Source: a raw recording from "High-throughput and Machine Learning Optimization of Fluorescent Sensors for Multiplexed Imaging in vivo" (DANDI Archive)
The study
The project optimizes genetically encoded fluorescent sensors and asks how well they report neuronal activity in vivo. Neurons in the primary visual cortex of living mice expressed one calcium indicator, green (eGCaMP2+ or jGCaMP7s) or red (jRGECO1a or jRCaMP1b). Several fields and depths per mouse were filmed by two-photon microscopy, during spontaneous activity (green) or drifting gratings (red).

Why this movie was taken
It is one of the spontaneous-activity recordings with jGCaMP7s (AAV9), from mouse G05 (P90), site 2, field 2, 160 µm deep; no visual stimulus is listed. jGCaMP7s brightens as calcium rises with firing. Left: fluorescence in gray. Right: dF/F of the same field, against each pixel's 25th percentile in this clip, with smoothing and dim pixels damped; black is -15.1%, white +125.7%, and fine flickering grain is noise. The clip lasts 59.6 s (150 frames, 0.4 s apart), an excerpt of raw frames 2645-4444 of 9640 at 30 Hz, 12 averaged per frame, so faster changes are blurred. No motion or bleaching correction is stated. Scale not recorded; the view may be rotated or mirrored. The clip was not chosen for its content.

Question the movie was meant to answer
What fluorescence changes, if any, does jGCaMP7s report in this field without visual stimulation, and where and when do they occur?

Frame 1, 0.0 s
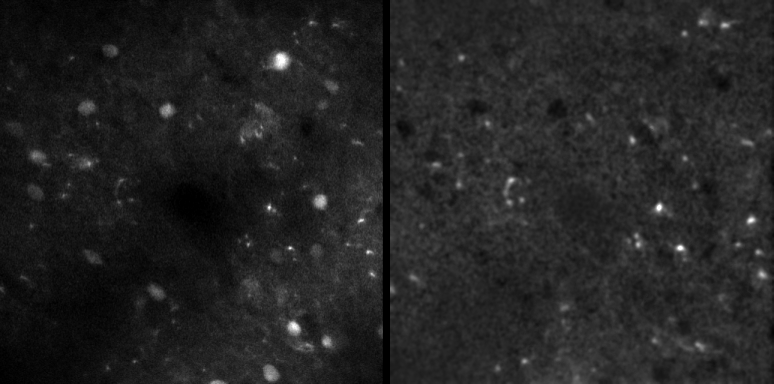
This is the upper cortex of a living mouse, probably layer 2/3 of primary visual cortex at 160 µm, where neuronal cell bodies sit in a dense felt of dendrites and axons. When a neuron fires, voltage-gated channels admit calcium, which binds jGCaMP7s and brightens it; pumps and buffers then clear the calcium, and this slow, sensitive indicator dims over roughly a second or more. With no stimulus listed, the recording asks which cells and processes become active on their own.

Scattered neurons express the sensor at different levels, and several somata look evenly filled, nucleus included, which can accompany strong or long expression, so resting brightness alone does not report firing. The large unlabelled gap near the centre is probably a blood vessel.

At this moment calcium is raised mainly in small compartments: puncta and short segments stand well above baseline in dF/F, while most somata blend into the background. The puncta are probably axonal boutons or cut dendrites; one curved row left of the vessel may be boutons lining an unlabelled cell body. Three somata in the upper left fall below their own baseline, suggesting lower calcium than later in the clip, although slight tissue movement could do the same.

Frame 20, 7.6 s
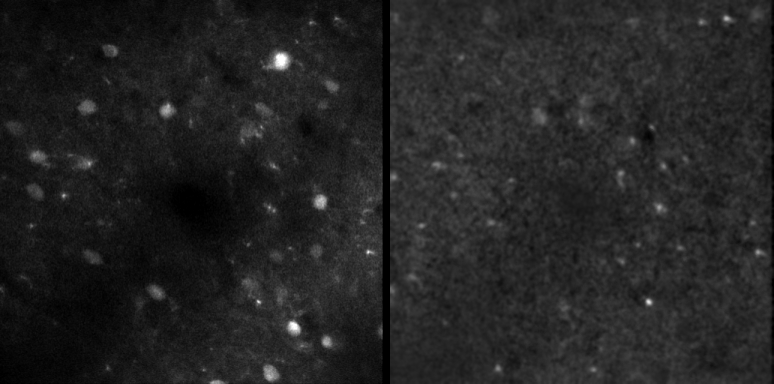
Small neuronal compartments take turns raising and clearing calcium, while most cell bodies report no clear transient. The curved row of puncta left of the vessel stays raised at 1.2 s, extending along its upper side, then fades from 2.4 s and is near background by about 5 s. Its members dim nearly together, as expected if one axon's boutons shared a burst of spikes, though a thin dendrite or several co-active axons could look the same.

Other sites follow their own timing. A short oblique process in the upper left lights from 3.2 s, peaks near 4.8 s and is almost gone now. A punctum near the bright lower-right soma appears by 3.2 s, peaks near 5.6 s and persists, while the strong one right of the vessel weakens. This staggering argues against one field-wide event.

The three somata below baseline earlier have mostly recovered without a clear transient. The tissue holds its lateral position, so sideways movement does not explain them, but because they shifted together, axial drift remains as plausible as calcium. Among the soft patches in the upper field, one about the size of a soma rises within 0.8 s and peaks near 5.2 s; it is probably a cell just out of focus that fired.

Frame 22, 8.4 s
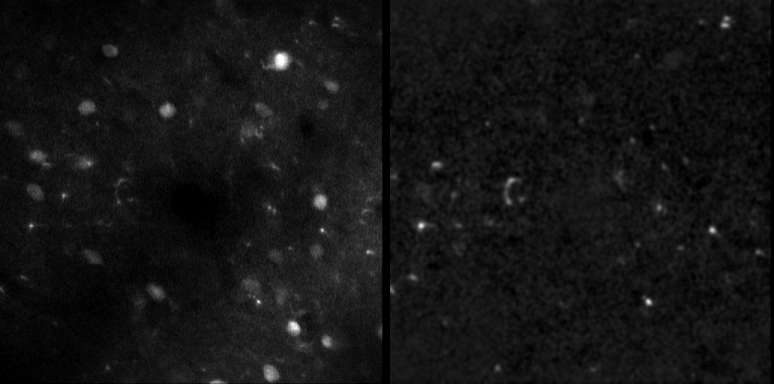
The curved process left of the vessel fires again. It is at background at 7.6 s apart from a faint spot at its upper end, reappears along most of its length at 8.0 s, and is brighter and nearly continuous at 8.4 s, with a separate punctum on its open side. The whole arc lighting together a second time, about 7 s after the first, strengthens the idea that it is one neurite, probably an axon curving around an unlabelled soma. A thin dendrite still fits.

Other compartments rise in the same window: a punctum near the left edge, already active near 5 s, climbs again, one below the bright soma at mid-right appears, and the pair at the upper right intensifies. A shared input could align them, but so could chance.

Meanwhile the diffuse signal falls across the field and the soft upper patches fade. Labelled somata keep their places and nearly all their brightness above their surroundings, so a focus shift is unlikely. Neuropil calcium is probably declining, although the fall is fast for this slow sensor. Most somata still show no clear transient.

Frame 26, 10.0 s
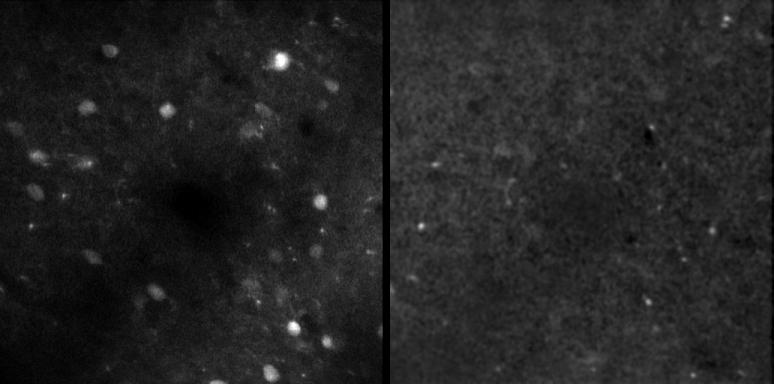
The curved process left of the vessel clears its calcium: from its peak at 8.4 s it dims along its whole length, leaving only a faint trace by 10.0 s. The punctum on its open side fades on much the same schedule, so it may belong to the same neurite. A decline over more than a second fits the slow unbinding of jGCaMP7s after a short burst, without renewed firing.

Other puncta also weaken, including those near the lower-right and mid-right somata and the upper-right pair, while the left-edge one remains raised but dimmer. Each loses signal at its own pace while labelled somata hold theirs, so separate recovery is likelier than a focus shift. A dark patch right of the vessel stays in one place, so it is probably a neurite below its usual calcium level for the clip, not displaced tissue.

The diffuse signal rises at 8.8 s, drops by 9.2 s and returns by 10.0 s. Somata barely change above their surroundings during the drop, which argues against movement or a general change in illumination. Neuropil calcium is the likeliest source, although a drop of about 10% dF/F within 0.4 s seems fast for this sensor. Most somata still show no clear transient.

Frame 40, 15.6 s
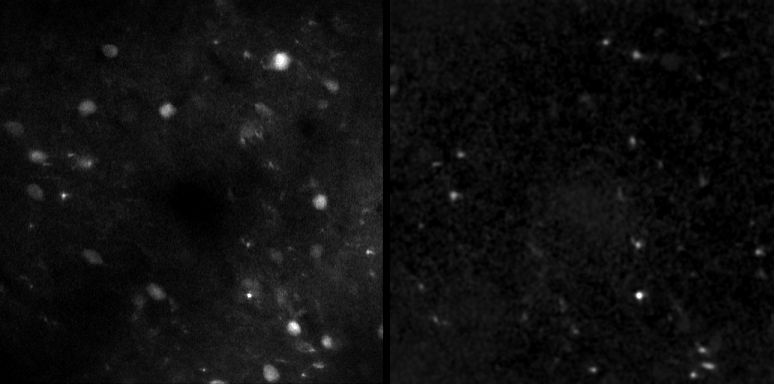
Several small neurites fire in turn, while cell bodies still show no clear transient. Beside the fading punctum near the lower-right soma, a neighbour switches on by 10.8 s and stays strong through 15.6 s. Five seconds of elevation outlasts the curved neurite's decay, so this probable bouton is likely being recharged by repeated spikes.

Among the left-hand somata, an oblique string of puncta is up by 11.2 s, gains a member by 12.8 s, then dims unevenly. The near-shared rise of two members suggests boutons of one axon, although another was already building and co-active axons remain possible. Puncta beside the soma below the vessel are raised from 10.8 s and largely fade by 14.8 s; another group near the lower-right edge peaks near 13 s.

The diffuse signal drops in two steps from 14.8 to 15.6 s, nearly everywhere that it can be measured; the vessel is too dark to show a change. Somata keep their places and nearly all their brightness above their surroundings, so a fall in neuropil calcium is likelier than tissue movement, though it is fast for this sensor. A punctum left of the bright upper soma is already up by 15.2 s, so it probably fired; another appearing with the last step is less certain. The ragged lower margin of one dim upper soma keeps its shape from frame to frame, suggesting neurites along its edge.

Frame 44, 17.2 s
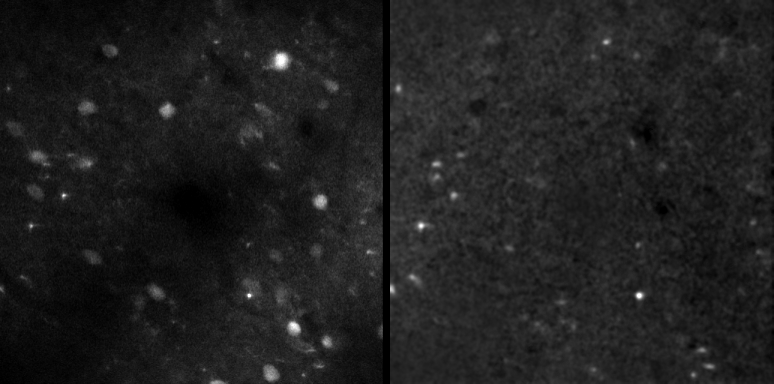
A group of small neurites along the left side of the field raises calcium almost together. A punctum below the left-hand somata, which was active earlier near 5 and 9 s and is dim at 16.0 s, is strong again at 16.4 s and peaks near 16.8 s, while two spots at the left edge and a short process at lower left also appear at 16.4 s. The diffuse signal is still low then, so their rise is probably firing rather than a general brightness change. They may be branches of one axon or separate axons sharing input.

The oblique string near those somata follows: one member brightens at 16.8 s and another at 17.2 s, as an older one below fades. The curved process rises weakly at 16.4 s, well under half its 8.4 s peak, which fits a smaller burst. The long-lasting lower-right punctum stays strong, consistent with continued firing.

By 17.2 s the diffuse signal jumps nearly everywhere. An upper-left soma looks dark in dF/F because it gains little signal of its own against the brighter surroundings. Somata keep their places and change by only a few percent above their surroundings, so the rise probably comes from neuropil calcium more than from movement or a stronger beam.

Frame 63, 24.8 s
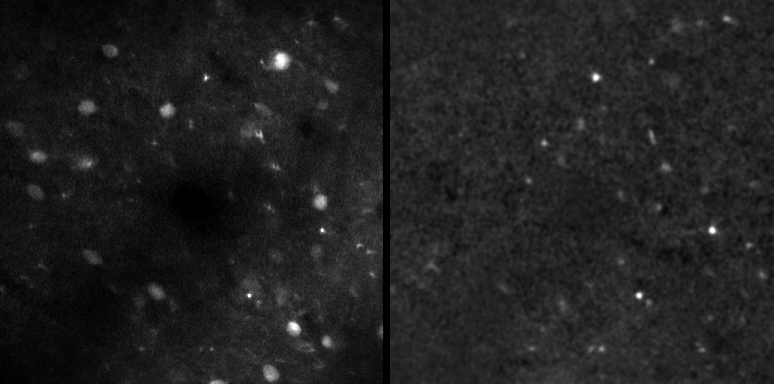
Activity passes from the left-side neurites to other small compartments. The left-side puncta clear unevenly: the oblique string has lost most of its signal by 20 s, but the strongest punctum lingers faintly to 22.4 s, perhaps because its calcium load was larger or some firing continued. A short row between those somata and the vessel is raised at 20.8 s and gone by 22.4 s, as expected for a brief burst in one neurite.

Right of the vessel, an oblique segment fires at 18.4 s and again at 20.8 and 22.8 s, each rise starting before the last has cleared. Strong puncta appear separately against the bright upper soma near 20.4 s, between that soma and the vessel by 23.2 s, and just below the mid-right soma by 24.4 s. With neighbouring somata steady, local firing, probably in boutons, is likelier than a focus shift. The lower-right punctum has stayed high since 10.8 s, supporting repeated spiking.

At 22.0 s two soft, soma-sized patches in the upper field rise within about 0.8 s and fade over the next 1–2 s, probably cells just out of focus that fired. No clearly labelled soma shows a transient.

The diffuse signal rises at 18.4 s, collapses by 19.6 s and partly recovers. Somata lose only a few percent above their surroundings in the collapse, so movement or changing illumination fits poorly and neuropil calcium is likelier.

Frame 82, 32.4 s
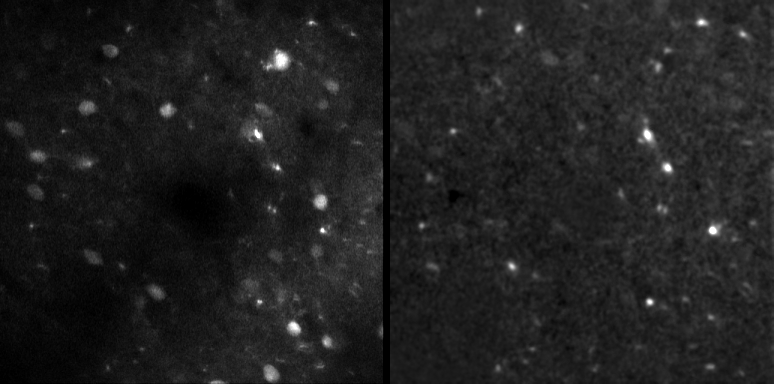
A chain of neurites to the right of the vessel raises its calcium and holds it there, the strongest sustained event so far. Its upper segment, still partly raised from firing at 22.8 s, brightens again by 26.4 s and once more by 29.2 s. A second punctum on the same line is strong by 28.0 s, with a faint bridge between them, and a fainter pair farther along rises too. This suggests one axon with boutons or a thin dendrite, although adjoining processes are possible. The two main sites stay high to 32.4 s, through stepwise gains that fit repeated spiking, while the lower pair dims.

The punctum between the bright upper soma and the vessel gives a clean decay: it loses half its gain about 3 s after its 23.2 s peak and is close to baseline only by 32.4 s. Near the lower-right soma, the long-lasting punctum fades between 26 and 30 s, and its neighbour becomes strong by 28.0 s. A probable bouton left of the soma below the vessel rises by 28.8 s. Diffuse signal falls at that moment, but somata keep their brightness above their surroundings, so a focus shift is unlikely. Cell bodies still show no clear transient.

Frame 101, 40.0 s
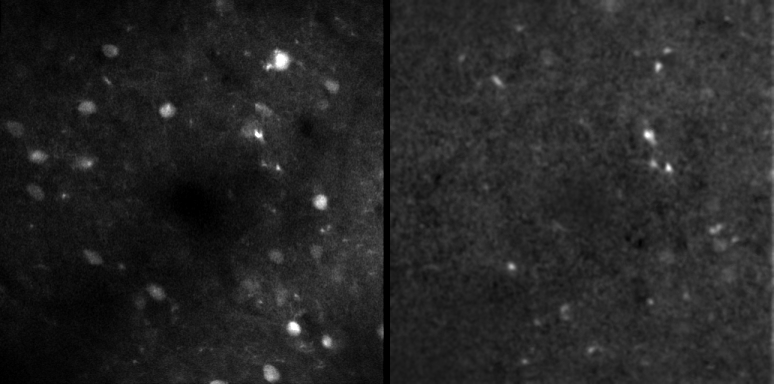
The chain right of the vessel reaches its highest calcium and then begins to lose it. Its upper site steps up at 33.6 s, is strongest near 34.4 s and holds a plateau to about 37.6 s, with a faint bridge to the lower site supporting a continuous neurite. The lower site declines earlier, from about 37 s. Both remain raised at 40.0 s, about 12 s after the lower site's onset. The isolated punctum that fired at 23.2 s lost half its gain in about 3 s, so this plateau probably reflects continued spiking, though slow local clearance could contribute.

Other compartments keep separate schedules. A punctum among the left-hand somata flashes at 32.0 s and more strongly at 34.8 s, then dims through about 39 s, while one against the bright upper soma, raised since 27.2 s, strengthens from 33.6 s. A punctum between the mid-right and lower-right somata switches on at 36.0 s and halves in about 3 s. The older mid-right and lower-right puncta fade. By 40.0 s an oblique process at upper left, probably the one active near 5 s, brightens again.

A spot beside the chain's lower site, faint by 36.8 s, is distinct at 40.0 s and may be another bouton. The diffuse surge at 38.8 s spares no measurable region and leaves somata only slightly brighter above their surroundings, as neuropil calcium would. Cell bodies still show no clear transient.

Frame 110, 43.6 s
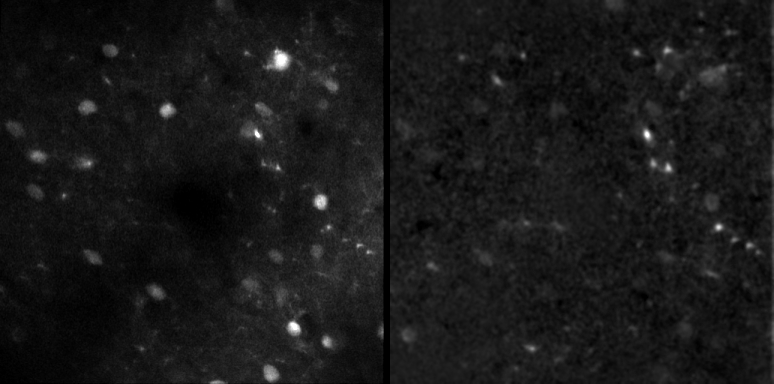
A row of small compartments between the mid-right soma and the nearest edge of the field raises its calcium in a sustained event. An outer member brightens at 40.4–40.8 s and its neighbour at 41.2 s; by 43.2 s about four puncta form a line, with the one nearest the soma strongest. The two outer sites had fired earlier in the clip, so these are recurring units. The alignment suggests boutons along one axon, but a spike would cross this distance in milliseconds, so a stagger of seconds is not conduction; separate axons, or bursts that recruit boutons unequally, could explain it.

The oblique process at upper left peaks near 41 s, then decays, much as it did near 5 s. The chain's upper site dims to about 42.0 s but is bright and compact again by 43.2 s, so it probably fired again.

From 42.4 s a soft patch rises over the upper-right soma and beside it, perhaps a dendrite or an out-of-focus cell. Most evenly filled somata now stand about 13–28% brighter above their surroundings than they did near 20 s. This shared, slow gain is unlike a spike transient and may be slowly rising calcium or slight axial drift. Soma outlines emerge at 43.6 s mainly because the neuropil signal around them falls.

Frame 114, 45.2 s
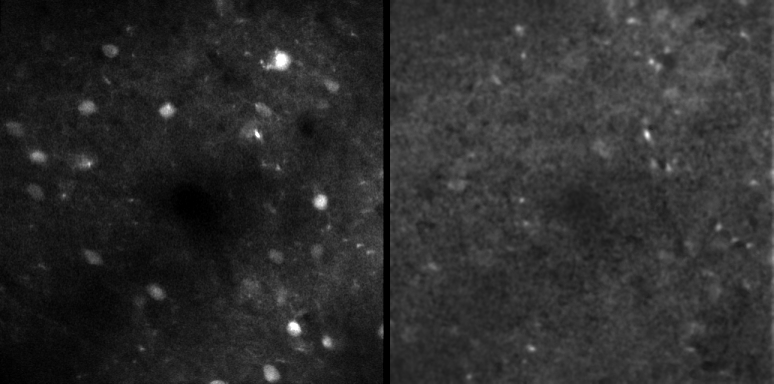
The two active chains lose calcium signal while the surrounding neuropil brightens. Right of the vessel, the upper site stays compact but weakens after 44.4 s, and the two lower puncta fade more. The row beyond the mid-right soma also dims, its outer members most slowly. Since these compartments fall while the background rises, a general brightness increase cannot explain their decline; calcium clearance after firing slows fits. The oblique upper-left process and a thin process at the vessel's lower-left side fade too.

The diffuse rise begins by 44.4 s and spreads widely by 45.2 s; the vessel is too dark to show whether it shares it. The same amount of signal is added over somata as beside them, so bright cells, including the upper one, look dark against their surroundings in dF/F. A stronger beam would brighten bright cells most, and movement would alter their shape, so synchronized neuropil activity is the best explanation. In mouse visual cortex, stimulus-independent neuropil fluctuations are highly coherent over at least 200 µm [PMC5519560]. Two puncta appearing against the upper soma at 45.2 s recur at a site active earlier, so they are probably boutons. A soft, soma-sized patch also rises just above the vessel, perhaps an out-of-focus cell firing. No clearly labelled soma shows a calcium transient.

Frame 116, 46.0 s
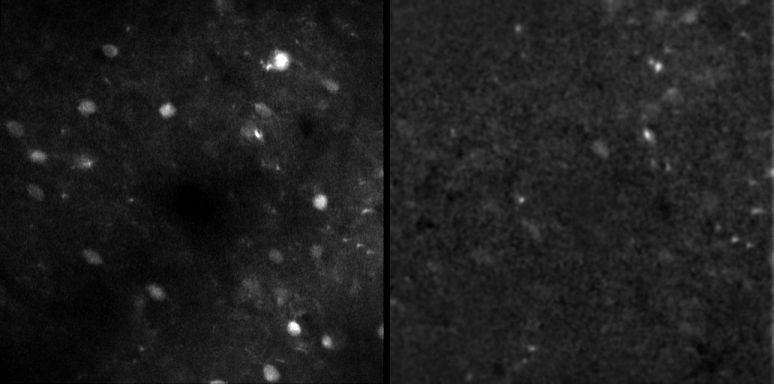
A few small compartments hold raised calcium while the surrounding neuropil signal collapses. The neuropil signal is still high at 45.6 s but falls nearly everywhere by 46.0 s, largely erasing its contrast with the vessel. Labelled somata keep their places and lose only about 3% above their surroundings, so tissue movement or dimmer illumination fits poorly. Neuropil calcium is the likelier source, although a fall of about 10% dF/F within 0.4 s looks fast for jGCaMP7s; calcium transients are especially brief in axons, dendrites and spines [PMC10060165], but the sensor's own unbinding still limits the decay.

Against this falling background, a punctum left of the vessel strengthens by 45.6 s and stays bright, and one beside the bright upper soma also intensifies. Both are probably boutons or neurite segments that fired. The soft patch just above the vessel peaks near 45.6 s and is weaker by 46.0 s; it is about the size of a soma, so it may be an out-of-focus cell with a brief calcium transient.

The right-hand chain's upper site remains raised while its lower pair fades. In the row beyond the mid-right soma, the nearest member dims while outer ones persist. No clearly labelled soma shows a distinct transient.

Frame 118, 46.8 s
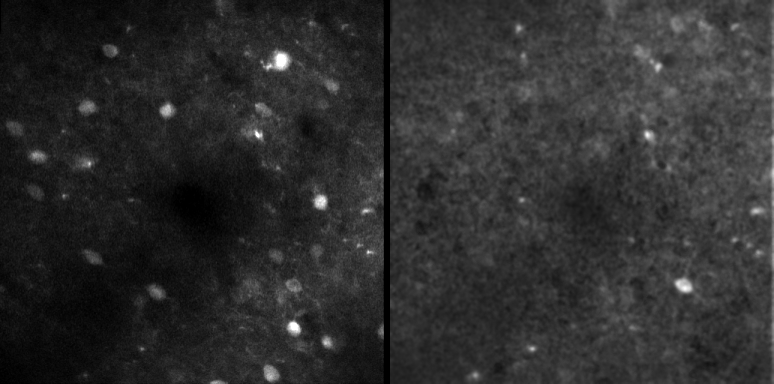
A neuron cell body fires, giving the first clear transient of an in-focus soma in the clip. The cell lies between the lower-right and mid-right bright somata and was almost invisible at rest. Its calcium signal is faint at 46.4 s and strong across the soma by 46.8 s, when it appears as a ring around a darker centre. This suggests that jGCaMP7s fills its cytoplasm but is largely excluded from the nucleus, unlike the evenly filled, brighter cells. A rise within about 0.8 s fits a burst of spikes opening voltage-gated calcium channels. Neighbouring somata keep their shape and brightness, so a focus shift is unlikely to explain it; its decay would test this.

Neuropil signal also rises from 46.4 s, while labelled somata gain only a few percent above their surroundings. Shared input could link this rise to the burst, though earlier neuropil swings came without one. Meanwhile the punctum left of the vessel dims, and the right-hand chain keeps calcium mainly at its upper site. A punctum near the lower edge also brightens.

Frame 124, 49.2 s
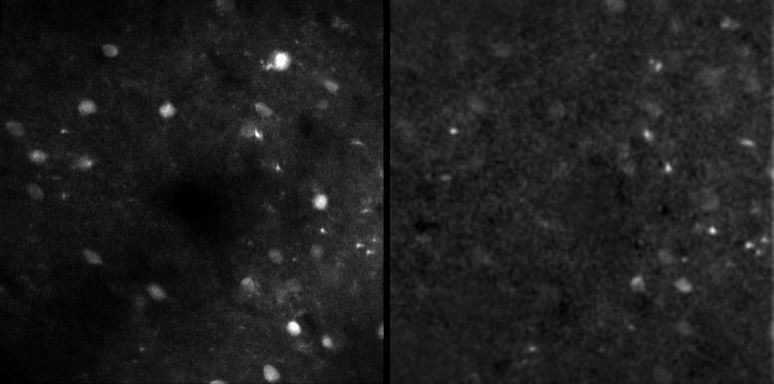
The neuron that fired at 46.8 s now clears its calcium: its soma dims to about half its peak over the next 2.4 s but stays above baseline. This fast rise and slow fall while the neuropil signal swings up and down support a true somatic transient. A second soma, between it and the vessel, brightens at 48.8 s and about doubles above its surroundings by 49.2 s. It was already dimly visible, and other labelled somata do not gain as much, so it probably fired too.

Right of the vessel, the chain's lower site switches on between 46.8 and 47.2 s as its upper site intensifies slightly. Two outer members of the row beyond the mid-right soma recharge at 46.8–47.6 s, soon after the first soma fired. A shared input could align them, but so could chance. These sites then dim slowly, as expected after new spikes reload a neurite. A separate punctum among the left-hand somata builds from 47.6 s, peaks near 48.4–48.8 s and starts to fade. The punctum just below the mid-right soma reappears only at 49.2 s, where it has fired before.

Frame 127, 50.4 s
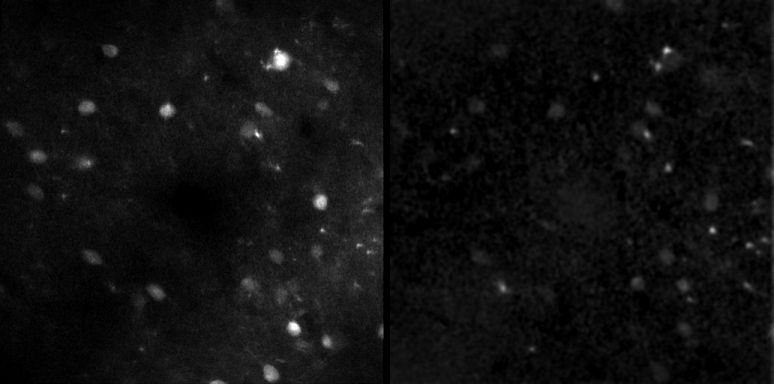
The two lower-right neurons clear calcium together. The soma that fired at 46.8 s keeps fading, and the second, between it and the vessel, also dims after 49.2 s. It dims just as other soma outlines become clearer, so its rise at 49.2 s was probably a small transient of its own rather than a focus effect.

Other small compartments take over. A punctum on the upper edge of the bright upper soma appears at 50.0 s and stays strong, one farther toward the vessel side appears at 50.4 s, and a short process between the two lower-left somata goes from faint to bright over the same 0.4 s. These are probably boutons or neurite segments firing separately. The right-hand chain weakens, while the punctum below the mid-right soma persists.

Neuropil signal falls in steps from 50.0 s while somata keep most of their brightness above their surroundings. Uniform dimming of illumination should lower both, and the tissue holds its position, so falling neuropil calcium fits best, with stray background light not fully excluded.

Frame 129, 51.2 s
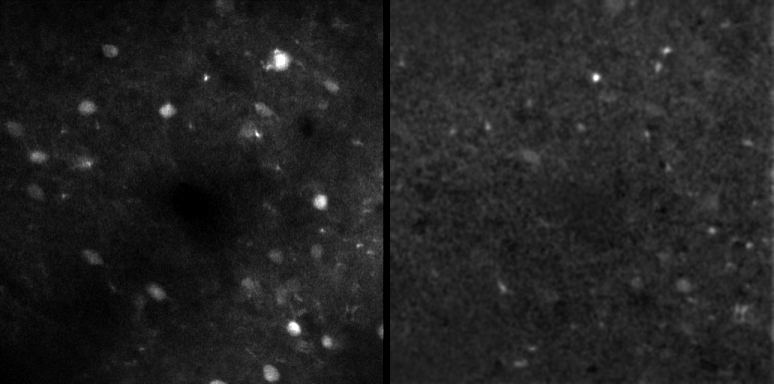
A small compartment between the bright upper soma and the vessel takes up a large calcium load. This punctum, faint at 50.4 s, is among the strongest signals in the field at 50.8 s and stays compact and bright at 51.2 s. It sits where a punctum fired at 23.2 s and reaches nearly the same peak, so the same bouton or neurite segment probably fired a similar burst again. Two weaker puncta join at 50.8 s: one near the left-hand somata persists, while one above the vessel is already fading. A soft patch above and left of the vessel at 51.2 s may be an out-of-focus cell beginning to fire.

The puncta beside the bright upper soma, the lower-left process and the mid-right punctum dim while the neuropil brightens, consistent with local calcium clearance. The soma that fired at 46.8 s still stands slightly above its surroundings, but the second is fading toward them.

Near the lower-right edge a small cluster of looped strands lights from nothing between 50.4 and 51.2 s. The tissue around it keeps its position, so these are probably thin neurites becoming active. Neuropil signal climbs through both steps while somata gain only a few percent above their surroundings, so neuropil calcium is the likelier source of the rise.

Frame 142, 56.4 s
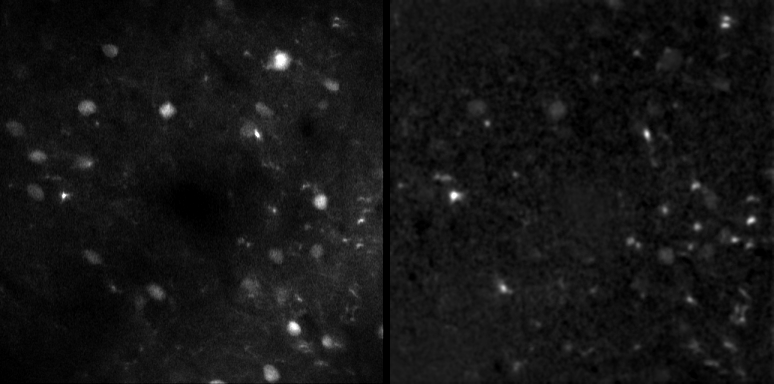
Many small neurites, mostly right of the vessel, raise calcium in a staggered sequence while the earlier load clears. The punctum between the bright upper soma and the vessel dims from 51.6 s, halving in about 2.5 s, and is nearly gone by 56.4 s, as expected once a burst ends. Beyond the mid-right soma, a probable bouton near the edge is strong by 52.8 s and stays raised. The upper site of the right-hand chain reactivates from 54.8 s; by 55.6 s a faint tail runs toward the lower site, strengthening the case for one neurite. Among the left-hand somata, a punctum present since 53.6 s surges at 56.4 s, and the lower-left process brightens again. Near the lower-right edge the looped strands persist, and a separate strand above them fires at 53.6–54.0 s.

Some cell bodies join in. The second lower-right soma, which rose at 49.2 s, brightens again at 52.8–53.2 s and decays over the next 3 s, probably a second burst. Soft, soma-sized patches also rise in the upper left, one from 51.2 s and lasting about 4 s, one near 53.6 s; they are probably out-of-focus cells.

Neuropil signal falls in uneven steps from 53.6 to 56.4 s. Somata lose only about 7% above their surroundings, so soma outlines emerge mainly because the neuropil dims.

